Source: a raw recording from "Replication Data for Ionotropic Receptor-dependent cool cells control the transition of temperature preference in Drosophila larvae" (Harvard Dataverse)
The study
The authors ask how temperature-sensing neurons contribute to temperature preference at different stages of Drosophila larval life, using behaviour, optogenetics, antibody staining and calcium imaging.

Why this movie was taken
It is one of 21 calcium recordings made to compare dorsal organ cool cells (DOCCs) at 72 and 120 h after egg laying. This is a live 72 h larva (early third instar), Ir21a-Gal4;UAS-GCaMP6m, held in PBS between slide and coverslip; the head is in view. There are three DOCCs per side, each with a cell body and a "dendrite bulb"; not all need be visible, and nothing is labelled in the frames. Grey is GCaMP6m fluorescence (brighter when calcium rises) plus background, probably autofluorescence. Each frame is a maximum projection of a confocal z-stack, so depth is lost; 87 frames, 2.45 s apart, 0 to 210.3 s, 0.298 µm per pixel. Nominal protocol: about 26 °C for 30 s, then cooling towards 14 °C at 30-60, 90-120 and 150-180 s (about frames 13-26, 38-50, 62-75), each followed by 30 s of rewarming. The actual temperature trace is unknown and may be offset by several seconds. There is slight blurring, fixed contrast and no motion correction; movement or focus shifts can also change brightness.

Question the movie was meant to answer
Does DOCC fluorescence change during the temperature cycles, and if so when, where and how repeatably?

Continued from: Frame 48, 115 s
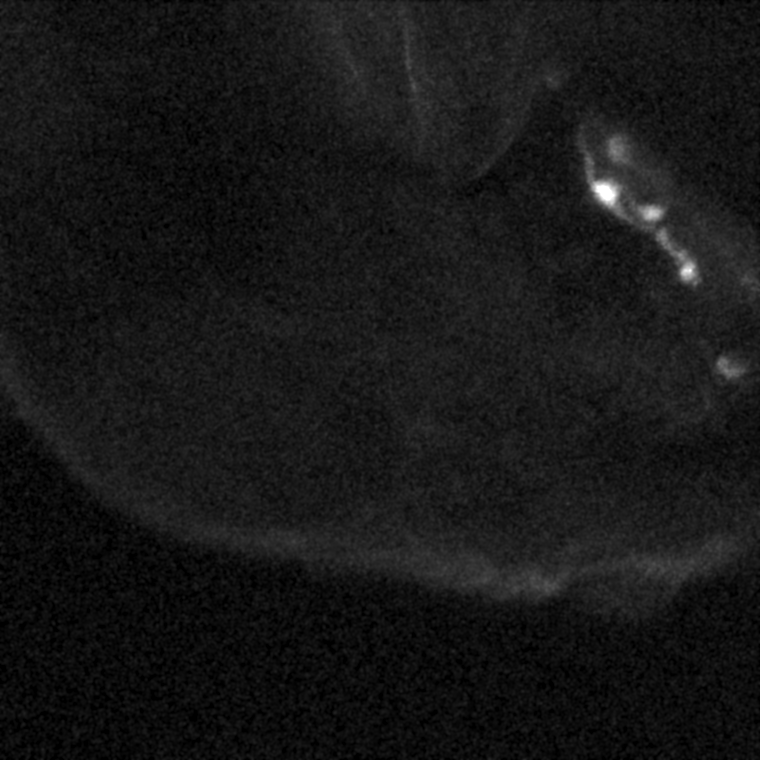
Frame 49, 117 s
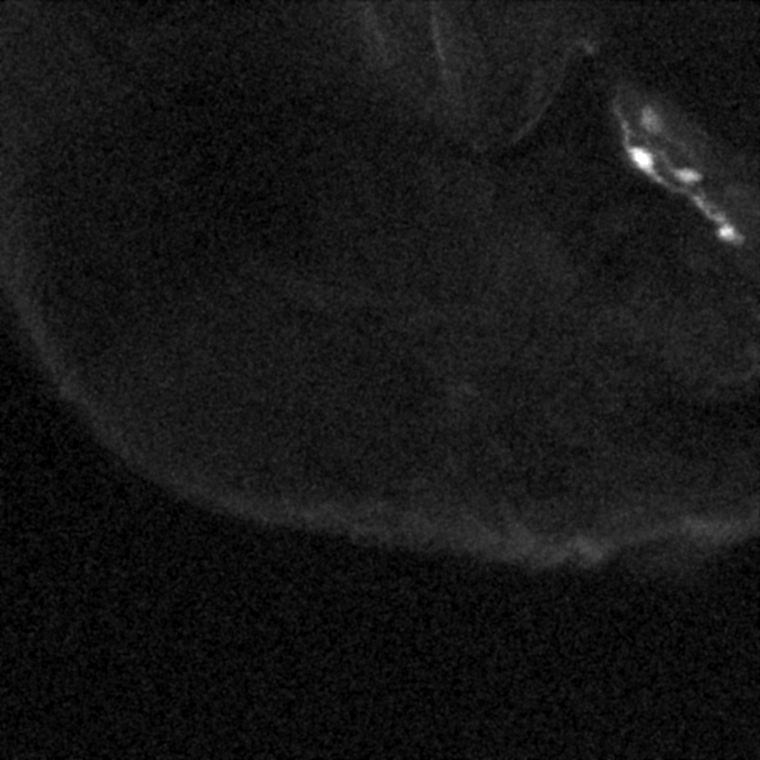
The cool cells hold their high calcium to nearly the end of the second nominal cooling, so cooling probably still drives them. The first cell's soma is saturated, its bulb is bright, and the third soma remains bright. The second soma is still a dim patch in the ganglion.

The first cell's axon and dendrite and the third cell's thin axon sharpen again, which supports blur rather than calcium loss as the cause of their softening at 115 s. Ahead of the third soma, the path to the tip looks like two closely apposed strands. A dimmer extension lies beside the first bulb, so the third cell's dendrite probably runs alongside the first's to a neighbouring bulb, although a motion-displaced copy is possible.

The head makes another large shift, yet soma-to-bulb distance is unchanged, so the organ is again carried along without stretch. The cuticular ring has probably been carried out of view, leaving the ganglion's glow as the better local control for the coming rewarming.

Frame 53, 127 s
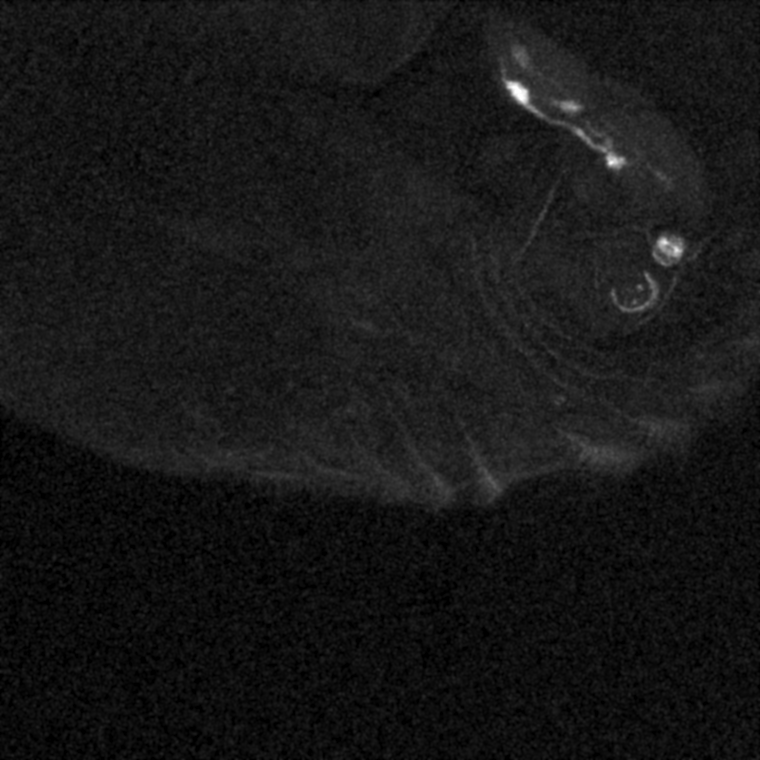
The first cool cell is still strongly active several seconds into nominal rewarming, while the other two are already letting go. The first soma stays saturated through the interval and its bulb is bright at 127 s, so the tissue probably has not warmed enough to close its channels, a lag like that of the first cycle. The third soma, bright at 120 s and then carried to the edge of view, has lost roughly 40% of its signal when it returns at 127 s. A cell that joined late in both cycles and weakened early in the first behaves as expected of a B-type cell needing stronger cooling. The second soma, although it joined with the first, has also lost about 40%. Since the head has just made its largest shift, nearly 60 µm, and surface cuticle has come into view, a depth effect could contribute to both.

A wavy strand alongside the first dendrite supports a neighbouring third dendrite, and a faint streak farther forward is probably the second's. The sharp forward cuticular structures reappear while the first neuron is bright, so their visibility does not require dim neurons, weakening depth as an explanation for the responses.

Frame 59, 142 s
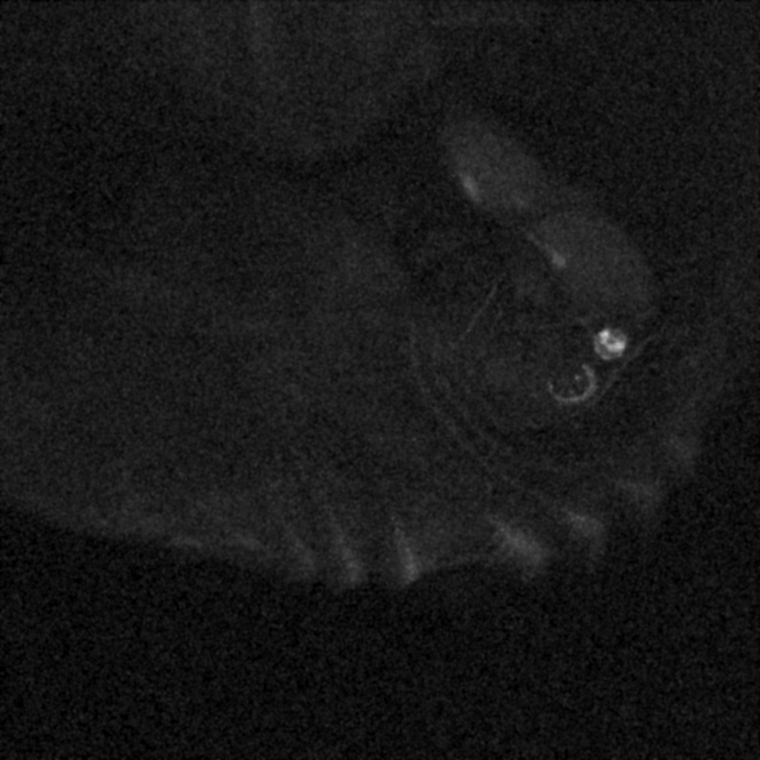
All three cool cells are shutting down for the second time, so the switch-off repeats as the onset did. By 130 s the third soma, the second soma and the first cell's axon have weakened, and the first soma has itself dropped out of saturation, while the head barely moves, about 2 µm, making a depth change an unlikely cause. The first soma, dendrite and bulb then fade step by step to faint traces by 142 s, the soma losing about half its signal every 4 s. The second soma sinks into the ganglion's glow by about 134 s, and the third is barely traceable by 139 s.

Across both cycles, the third cell joins late and weakens before the first, consistent with it needing stronger cooling, although its weaker signal would also disappear sooner.

The first cell's fall becomes clear about 7-10 s after nominal rewarming begins, probably because tissue temperature lags. The gradual fade suggests that channels close as warming proceeds while pumps and exchangers clear calcium. The head drifts steadily, but the ganglion's glow persists and the cuticular structures dim only slightly, so focus loss cannot explain most of the fall.

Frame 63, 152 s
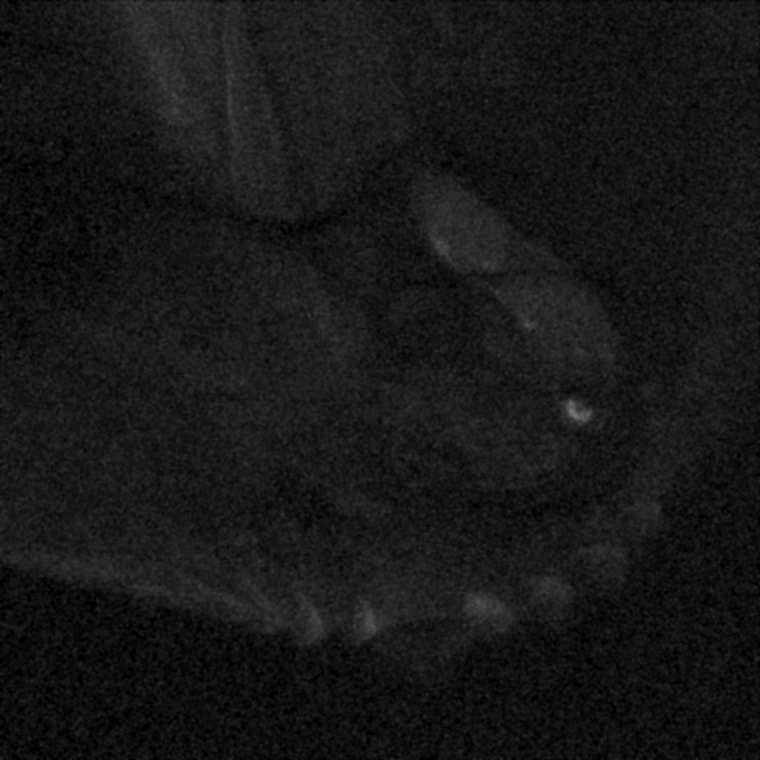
The cool cells have settled to low calcium at the end of rewarming, and the third response has not begun. The first cell's soma and bulb fade a little further, leaving a thin streak on the flank of the ganglion and a small spot farther forward, and the second and third cells cannot be told apart from the ganglion's glow. With the transduction channels probably mostly closed, clearance has caught up with calcium entry. Silence at 152 s, just after nominal cooling starts, fits the lag seen in the second cycle.

The head drifts steadily, with soma-to-bulb distance unchanged, and between 149 and 152 s the imaged depth shifts: the dome's cuticle dims by about a third, the neighbouring ring vanishes, and streaks appear in tissue behind the organ. The same dimming came about 5 s ahead of the neurons in the second cycle and together with them in the first. Here it comes without neuronal brightening, so a depth shift alone does not light the cells. Its recurrence at nearly the same point of the protocol suggests the chamber contracting as it cools, although larval movement remains possible.

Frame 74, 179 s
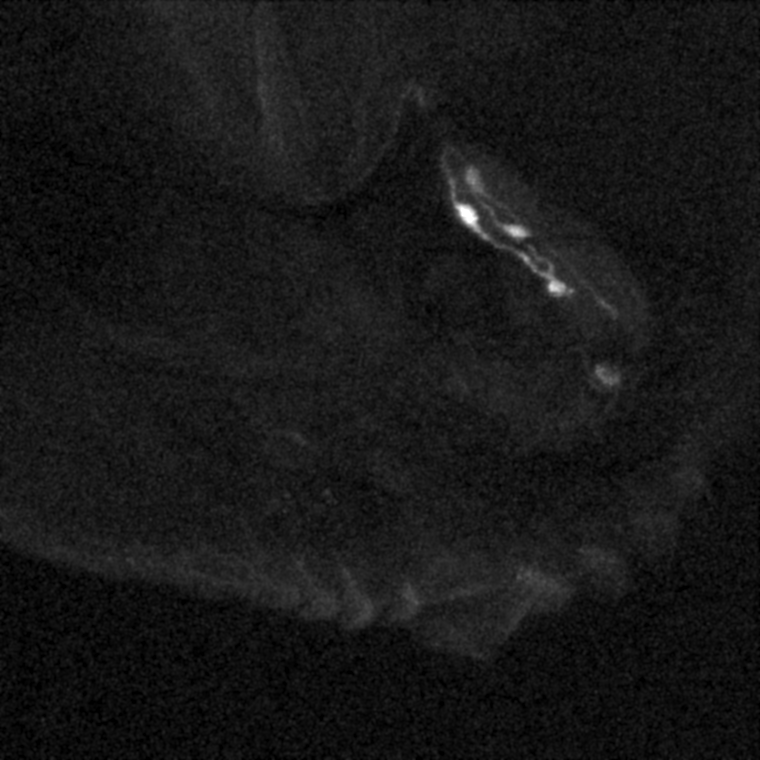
The cool cells answer the third cooling in the same sequence as the second, so the response is repeatable. The first cell is still low at 159 s; at 161 s its soma and axon have risen together while the bulb has not; by 164 s the soma is saturated, and by 166 s the bulb is intense too. This one-frame lag of the bulb has now occurred in every cycle, though scan timing within each stack remains possible. The second soma and its forward dendrite tip appear by 164 s, again dimmer.

The third soma is faint at 169 s and bright by 171 s, while the second soma beside it barely changes. This favours late recruitment over tilt, probably through the colder threshold or slower response of a B-type cell. Its wavy dendrite reaches the first cell's bulb, supporting the neighbouring ending proposed earlier.

The dome had already dimmed by 152-154 s and stays at that level while the first soma rises several-fold, so its depth shift does not explain the response. Onset is about 9-11 s after nominal cooling, probably through thermal lag, and all three cells remain active at 179 s.

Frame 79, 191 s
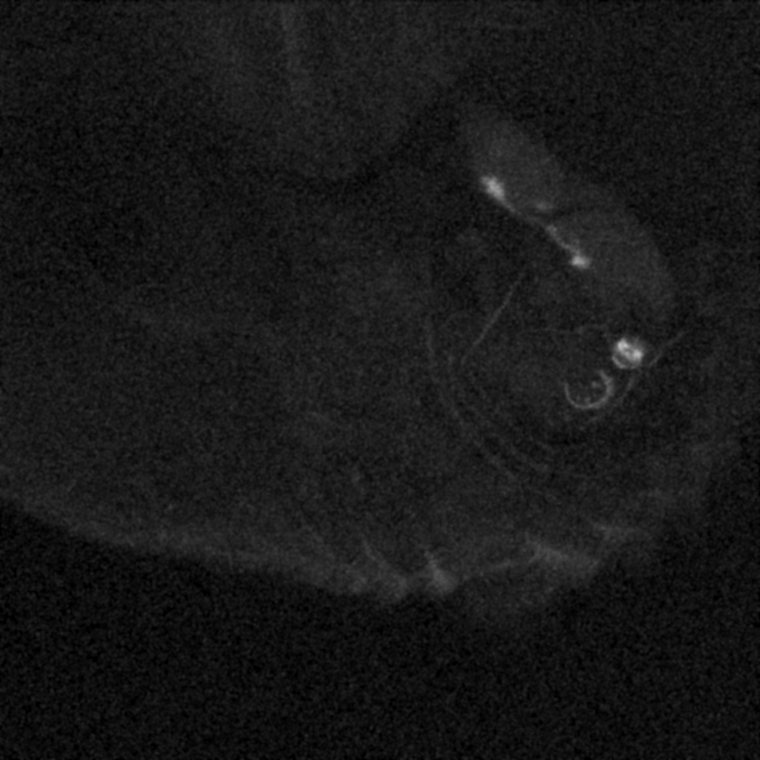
All three cool cells are switching off a third time, so both halves of the response now repeat in every cycle. They remain active through 183 s, with slight dimming at most. By 186 s the third soma and its dendrite, the second soma with its forward tip, and the first cell's axon have all weakened, while the first soma is still near saturation. That soma clearly dims from 188 s, and by 191 s only a reduced soma, thin dendrite and bulb remain, with a trace of the third cell.

The imaged depth also shifts, since the dome and fine surface lines sharpen from 181 s, before the neurons fade. But the third dendrite disappears while the first cell's beside it stays sharp, so falling calcium explains more than focus. The axon loses about two-thirds of its signal by 186 s while the bulb, which is not saturated, loses only a few per cent. Faster clearance from a thin process could do this, but the second soma, close to that axon, weakens at the same moment, so depth is at least as likely.

The decline starts roughly 3-6 s after nominal rewarming, somewhat sooner than before. The tissue may have warmed earlier this time, or the cells may have adapted.

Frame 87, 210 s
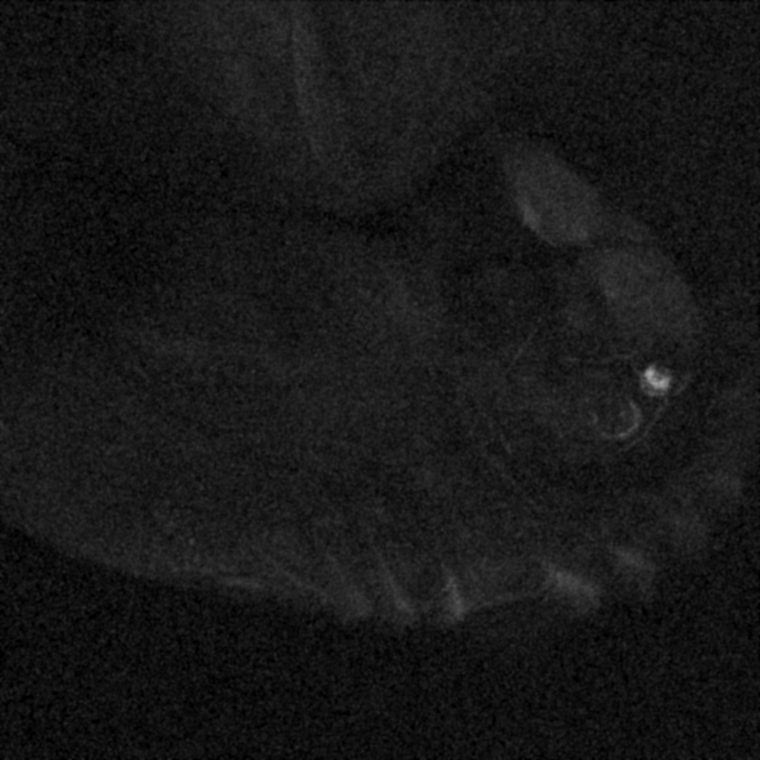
The cool cells complete their third shut-down and end the recording at low calcium, as expected if warming has closed most of their transduction channels and clearance has caught up with calcium entry. The first cell fades along its whole length: soma and bulb are still distinct at 193 s and much weaker by 198 s, the dendrite is lost by about 201 s, and by 210 s only a streak remains on the ganglion's flank. The fade slows toward the end, as a decay to baseline would. The third cell's trace is gone by 198 s, and the second stays unresolved. The ganglion's glow and the forward ring persist as the head drifts, so focus loss explains little of this.

Across three cycles, this larva's cool cells reliably rise with cooling and fall with rewarming, after a lag, and the third cell joins late each time, as a B-type cell would. Whether its threshold is colder here needs the real temperature trace. Saturation prevents comparing the first soma's peaks, but the third soma, almost free of clipping, peaks about 20% lower in the second and third cycles than in the first, through adaptation, bleaching, milder cooling or depth.

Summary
Dorsal organ cool cells turn falling temperature into calcium entry; other work shows this needs Ir21a, Ir25a and Ir93a. In this larva the first cell's soma and dendrite were already visible at 0 s, and no sustained rise occurred through the nominally warm baseline. At 32 s the first cell's soma saturated and its axon lit, its bulb followed by 34-37 s, and a dimmer second cell appeared; a third was evident by 44-46 s. All three faded during rewarming, and the first was barely visible by 88 s. The sequence repeated, with onset at 98-100 s, the third cell at 108 s and near-extinction by 142 s, then again with onset at 161-164 s, the third cell at 171 s and fading from 186 s. Cooling probably opens transduction channels, while rewarming closes them and lets pumps and exchangers clear calcium; the first soma's signal then halves about every 4-5 s. The head moved throughout, probably by muscle contraction, and carried the organ along with little stretch.

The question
Yes: DOCC fluorescence rises and falls in all three cycles, in soma, axon, dendrite and bulb. The movie answers this clearly for the first cell (soma rises at frames 13-14, 40-42 and 66-68; falls at about 30-37, 53-59 and 77-84). The third is also clear, rising at frames 19-20, 44-45 and 70-71. The second is dimmer and appears and fades with shifts in imaged depth, so it answers only partly. Movement cannot explain the responses: the ganglion's glow stays nearly steady; at frames 44-45 the third cell brightens while the organ moves less than 1 µm; and the dome ahead dims several seconds before the second and third responses, without lighting the cells. Onsets lag nominal cooling by about 2, 8 and 11 s, which may reflect temperature timing. Saturation prevents comparing the first soma's peaks; the third soma's peak is about 20% lower after cycle one. One 72 h larva cannot address age.

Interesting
1. The third cell joins about 12-14 s after the others in cycle one and about 7 s after in the next two, and weakens before the first. Its anterior soma, short dendrite and late response match the B-type cell, which in other work is activated at a lower temperature than the two A-type cells (PMC11459462). A sister 72 h recording also shows two cells first and a more anterior one later. I am confident of the order and fairly confident of the identity; whether threshold or speed sets the delay needs cooling steps with logged temperature.

2. In each cycle the first cell's soma brightens, with its axon, about one frame before its bulb, although IR25a protein is strong in bulbs (PMC4851551). Spikes may load soma and axon first. Confidence is low, because z-slices are taken at different moments and the soma clips. The axon's early fade, at 66-71, 127-130 and 186 s, coincides with loss of the second soma and may be depth. Fast single-plane imaging, with and without tetrodotoxin, could decide.

3. At 88, 142 and 210 s the first soma stands above the ganglion's glow by about a third or less of its 0-29 s level, while that glow drops only about 10%. Since A-type cells can be active at 26 °C, warming or prior activity may suppress resting calcium; bleaching, a cooler start or depth could contribute. Confidence is moderate. Recordings held at constant temperature and ratiometric imaging would separate these.

